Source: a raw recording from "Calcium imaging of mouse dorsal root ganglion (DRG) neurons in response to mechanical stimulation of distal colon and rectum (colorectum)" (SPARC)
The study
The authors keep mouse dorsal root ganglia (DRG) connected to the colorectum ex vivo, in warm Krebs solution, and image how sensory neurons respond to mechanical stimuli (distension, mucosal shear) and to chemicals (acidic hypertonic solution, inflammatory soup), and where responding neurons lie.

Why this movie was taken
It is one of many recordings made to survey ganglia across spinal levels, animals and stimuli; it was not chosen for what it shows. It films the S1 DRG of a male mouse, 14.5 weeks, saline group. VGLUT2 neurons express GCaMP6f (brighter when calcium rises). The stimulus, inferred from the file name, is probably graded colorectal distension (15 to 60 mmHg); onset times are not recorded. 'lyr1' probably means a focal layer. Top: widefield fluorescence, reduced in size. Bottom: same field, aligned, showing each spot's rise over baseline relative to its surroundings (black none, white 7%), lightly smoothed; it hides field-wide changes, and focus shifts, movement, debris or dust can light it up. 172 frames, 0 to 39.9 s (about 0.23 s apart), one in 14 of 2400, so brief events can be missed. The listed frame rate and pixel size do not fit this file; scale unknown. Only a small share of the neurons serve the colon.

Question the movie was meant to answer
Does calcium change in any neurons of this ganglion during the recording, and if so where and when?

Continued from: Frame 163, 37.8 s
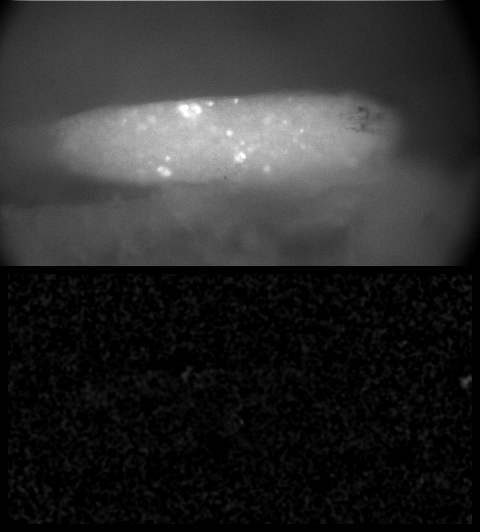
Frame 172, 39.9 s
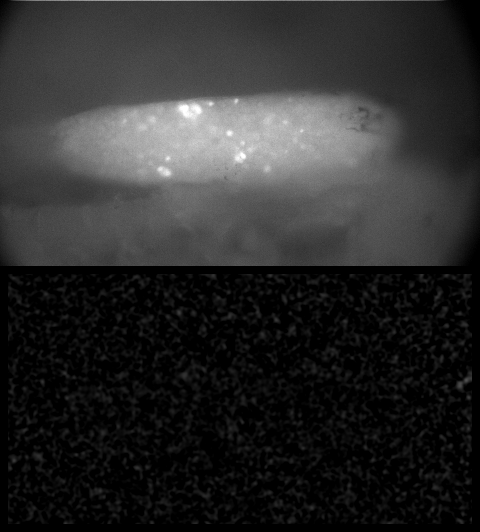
The ganglion stays silent to the end of the recording: no neuron raises its calcium from 37.8 to 39.9 s, so the joint quiet now lasts more than 10 s. The coarser grain at 39.9 s covers tissue and surroundings alike, as in the first frame, so it is noise. The faint signals at the bright clusters weaken into that noise without ever filling a soma, and the spot at the field border changes shape and shifts slightly, which supports drifting material or movement.

Over the whole movie, three neurons showed clear, repeated calcium rises between about 0.5 and 28 s, and two or three others fired weakly. Fresh rises followed within about half a second of small shifts of the whole preparation at 0.5, 6.8, 13.3 and 19.8 s, and the last two displacements each ended after about 5 s. This matches four distension steps of 5 s, the protocol of earlier work (PMC6513768), so a colonic stimulus is the probable shared input, with each ending differing in threshold, delay or adaptation. The third neuron's lone late bursts show that they can also act separately. Pressure itself is not recorded, so the step levels remain a guess.

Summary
This S1 ganglion holds the cell bodies of sensory neurons. Spikes, probably from distant endings, invade a soma and open calcium channels, so GCaMP6f brightens; when spiking slows, pumps and mitochondria clear the calcium and the signal falls. The ganglion was almost quiet at first. One neuron near the middle began to rise at about 0.5 s, a second at about 2.6 s, and a third, toward the end opposite the debris, at about 7.0 s. Their somata peaked at roughly 14, 12 and 19% above rest. The whole preparation jolted at 0.5 and 6.8 s and was displaced from 13.3 to 18.3 s and from 19.8 to about 24.8 s. Each time, one or more neurons fired within about half a second, and calcium fell in the gaps. All three were high together from about 14 to 17 s and 20.5 to 22.4 s. Weak cells joined at about 15 to 18 s and 21.5 to 24.5 s. The third fired alone near 25.6 and 27.2 s. All signals were gone by about 29.2 s, and the ganglion stayed silent until 39.9 s.

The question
Yes: calcium changes clearly in three neurons, and weakly in a fourth (between the first neuron and the debris end) and a fifth (between the second and first), with a possible sixth at 16.8 s. The third neuron's onset at 7.2 s, the three raised together at 14.7 s, and the weak cells at 23.8 s show this best; the frames at 0.0 and 39.9 s show the quiet before and after. The timing of the tissue shifts, about 6.5 s apart with displacements of about 5 s, matches a series of four 5 s distension steps as in earlier work (PMC6513768), and the same spacing occurs in other distension recordings from this ganglion. Distension is therefore the probable cause, but pressure was not recorded, and sparse sampling could miss brief responses.

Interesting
1. The neurons seem to read the steps differently. The first answered every step; the second was late on the first and strongest on the last two; the third skipped the first, as a high-threshold ending would, then peaked lower on each later step (about 19, 14 and 13%), which suggests adaptation. I am fairly sure of the timing and unsure of the thresholds. A logged pressure trace and steps in random order would test it.

2. The responders were dim or only modestly bright at rest, while the brightest somata showed no convincing transients. Bright cells may be injured, calcium-loaded or simply serve other targets. I am fairly sure of the contrast, not the reason. A viability dye, colonic retrograde tracing and nerve stimulation could separate these.

3. Neurons at the same places as these three also fire during a mucosal shear recording of this ganglion, and the first is sometimes active outside any tissue shift in other recordings. They may sense both stretch and shear, a class earlier work did not find in S1 (PMC6513768), or fire spontaneously as well. Confidence is moderate that they are the same cells and low on the reason. Repeated trials of each stimulus with long unstimulated baselines would help.

